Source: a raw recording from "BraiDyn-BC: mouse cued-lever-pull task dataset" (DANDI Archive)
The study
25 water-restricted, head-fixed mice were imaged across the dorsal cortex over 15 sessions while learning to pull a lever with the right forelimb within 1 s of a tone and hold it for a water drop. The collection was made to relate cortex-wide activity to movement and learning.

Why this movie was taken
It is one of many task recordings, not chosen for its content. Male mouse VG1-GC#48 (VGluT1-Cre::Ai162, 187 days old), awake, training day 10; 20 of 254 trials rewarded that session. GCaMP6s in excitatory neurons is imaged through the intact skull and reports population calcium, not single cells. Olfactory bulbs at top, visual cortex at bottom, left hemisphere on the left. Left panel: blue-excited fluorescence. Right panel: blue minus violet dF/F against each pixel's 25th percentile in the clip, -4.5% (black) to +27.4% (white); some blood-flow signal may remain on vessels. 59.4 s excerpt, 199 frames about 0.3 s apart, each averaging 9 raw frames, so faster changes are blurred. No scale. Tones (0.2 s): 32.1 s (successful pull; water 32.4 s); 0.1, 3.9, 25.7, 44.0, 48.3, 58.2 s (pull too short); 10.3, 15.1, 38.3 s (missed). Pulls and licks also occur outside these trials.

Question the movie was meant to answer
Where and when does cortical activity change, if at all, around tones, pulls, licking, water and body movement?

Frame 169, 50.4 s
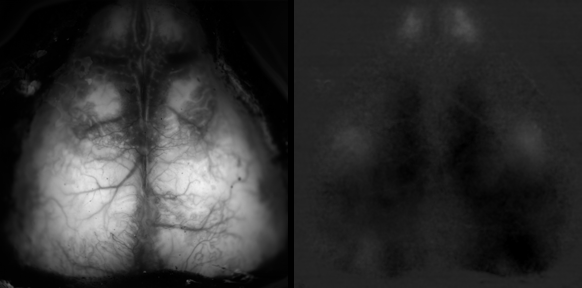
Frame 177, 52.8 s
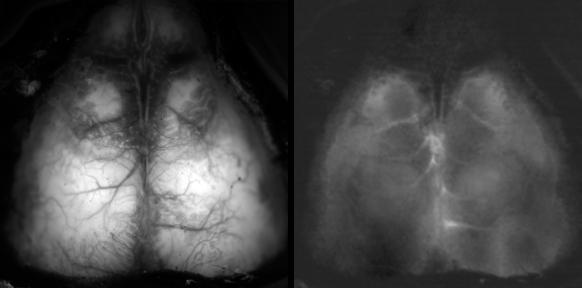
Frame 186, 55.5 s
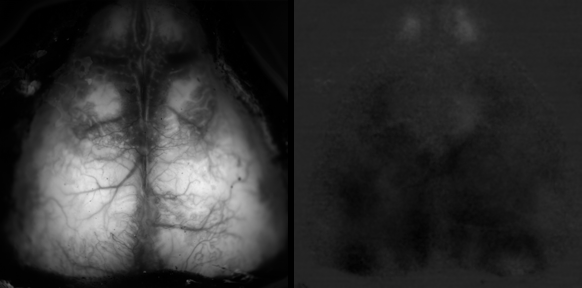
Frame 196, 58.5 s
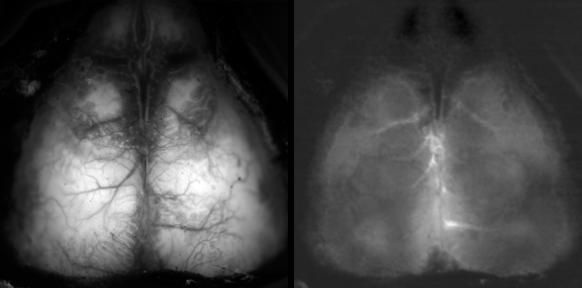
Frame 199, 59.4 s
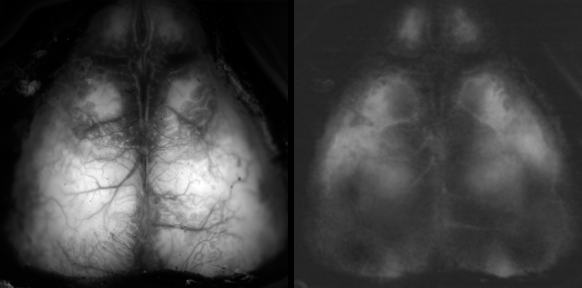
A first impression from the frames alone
Large bilateral visual and medial frontal event with no recorded tone, pull or lick, coinciding with a trace of tissue displacement. Seen: at 55.8 s, within one frame of near silence (55.5 s), both visual areas brighten strongly together with medial frontal bands, while sensorimotor cortex stays dark. The event falls by 56.4 s, and the same visual areas are below reference at 57.0 s. The notes do not mention that this frame also carries a fine emboss-like relief over the frontal bone, the vessels and debris at the window edge, which other displayed frames lack. Inference: a small abrupt displacement accompanied the event, so a blink, saccade, flinch or external flash is a real alternative to a purely spontaneous event. Relief at sharp edges cannot by itself produce the smooth, areal brightening. Known: medial frontal and cingulate cortex is linked to visual cortex and to eye and orienting movements.

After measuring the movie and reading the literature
Visual burst is real; the twitch probably isn't
A roughly one-second burst in both visual areas and the medial frontal cortex, with no tone, pull or lick recorded nearby, is genuine and recurs in full in three of five other recordings, but the apparent tissue movement with it is best explained by the image-alignment step reacting to the brightness change.

What could not be tested comes first: without eye and body video the trigger of this burst is unknown, and without the registration vectors the cause of the image shift is inferred.

At 55.8 s both visual areas light up within one 0.3 s frame, together with a V of medial frontal cortex, stronger on the right. The last pull ended at 54.3 s, the last lick at 53.8 s, and the next tone is at 58.2 s. Right V1 rose from -2.0 to 19.2% and left V1 from -2.3 to 12.9%, the largest visual jump of the clip, while lateral somatosensory cortex barely changed. It held for two frames, fell, and dipped slightly below reference. In this one event the medial surround outlasted the visual core.

This is calcium activity. Nothing outside the brain brightened, inferred violet did not rise, and a 0.17 px shift changes V1 averages by only 0.2-0.3%. Averaging nine raw frames blurs its onset but could not create it.

How general is it? The looser visual pattern matches 33 times in six clips, but the full pattern (both visual areas, medial frontal cortex, quiet somatosensory cortex, no recorded behaviour within 1 s) occurs in only 7 of 33, spread over 4 of 6 clips and 3 mice. Two clips have none. Matches neither seek nor avoid recorded behaviour, and other visual frames used as templates match nearly as often. It is therefore a recurrent visual event with a variable frontal part, not a proven distinct type.

The first reader's added clue, the emboss-like relief, is there: bone and debris alike sit about 0.16 px off in frames 187 and 188. It should not be read as the animal moving. The authors aligned blue frames to an average and applied the shift to both channels. In synthetic frames without movement, the measured activity alone makes cross-correlation ask for -0.12 and -0.14 px; over the clip r = 0.83, with no excess at the event. In 33 of 33 matches no residual shift reaches 3 SD. Against this, other5 shows far less shift than simulated, phase-only correlation gives none, and other2 fits only moderately. A small or fully corrected twitch remains possible, and the load bin holding the onset is not quiet.

The nearest paper opened, PMC6510533, already describes bilateral ongoing activity without obvious movement. Saccades can drive mouse V1 even without retinal input. What is left as new is modest: seven abrupt visual-frontal bursts of unknown trigger, and a caution that sub-pixel shifts in these motion-corrected data follow brightness in 5 of 6 clips and should not be used as a movement signal.

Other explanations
Percentages for the burst's trigger are judgement, not measurement.
Real twitch or flinch causing the relief (about 10%): no excess over the brightness prediction at frame 187 (residual -0.011 px). For: the shift is the clip's largest, load is 1.8 in the bin holding the onset, and a movement smaller than the 0.027 px residual SD or fully corrected would be missed.
Saccade or other eye movement as trigger (about 35%): mouse V1 responds to saccades after retinal block. Untested here.
Blink (about 15%): could change light from the 910 nm lamp or leaked excitation. Untested.
External flash (about 5%): sessions were in a dark closed box, the visual LED is described for sensory mapping, full-pattern events recur in three other recordings, and some visual changes are mainly right-sided (main frame 159, other2 frame 41).
Spontaneous or arousal-linked pattern without eye movement (about 40%): untested.
Optical or blood-flow artefact (under 5%): inferred violet does not rise; -0.17 px changes V1 means by 0.2-0.3%. It can reach 3-6% in single edge pixels, so the relief itself is optical.

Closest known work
Nearest: PMC6510533 (opened by keyword). Widefield voltage and calcium in mice; ongoing activity is largely bilateral, strongest near the midline, without obvious movement. Same: bilateral ongoing events without a stimulus. Differs, and all that is left as new: an abrupt V1 plus medial-frontal burst with quiet somatosensory cortex, 7 events in 4 clips from 3 mice.
PMC5328594 (opened by keyword): spontaneous mesoscale motifs over areas including visual, retrosplenial and cingulate cortex, awake and anaesthetised. Same kind of phenomenon; differs: spike-triggered averages.
PMC9534749 (opened by keyword): V1 neurons respond to saccades after retinal TTX. Offers a trigger; differs: single neurons.
PMC10506534 (opened by keyword): 9.4% of neurons across mouse visual areas are saccade-responsive. Differs: cellular, no medial frontal measure.
Registration bias: PMC9142688 (PatchWarp) and PMC4754735 (moco) were seen only as search openings, not opened. No opened paper tests the bias.

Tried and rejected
Twitch reading: first looked stronger, because visual matches carry -y shifts (circular-shift p 0.005 in five of six clips, 0.126 in other5). Rejected as the leading view when brightness explained the shift (r -0.81 with the vertical brightness centroid without frames 187-188).
My own wider claim that the whole pattern recurs in every clip: rejected. Only 7 of 33 matches meet all criteria; none in other4 or other5. The other6 frame 19 example has a weak medial frontal rise (1.3 against 13 in V1).
Template specificity: up-down flip gives no match (max r 0.62), but that is a weak control. With 40 large frame changes of the main movie as templates, frame 187 and its reversal-phase frame 189 have the most matches above r 0.8 in the other five (14 each), yet frame 29 has 13 and frame 21 has 11. So the template captures a general visual change.
Relief energy alone: not specific, frame 163 exceeds 187.
First simulation failed on a software argument; replaced by an upsampled cross-correlation that recovers a known 0.5 px shift as -0.5.
Averaging and projection: 9 raw frames per movie frame blur onset and order, and could hide a brief twitch; they cannot create a two-frame areal rise from nothing. The per-pixel 25th-percentile baseline of this excerpt sets 'below reference' and so the undershoot size. Display range and gamma were inverted, not measured. A 59 s excerpt cannot give rates per session. Other mice were not atlas-aligned. The relief, by contrast, probably is a product of processing.

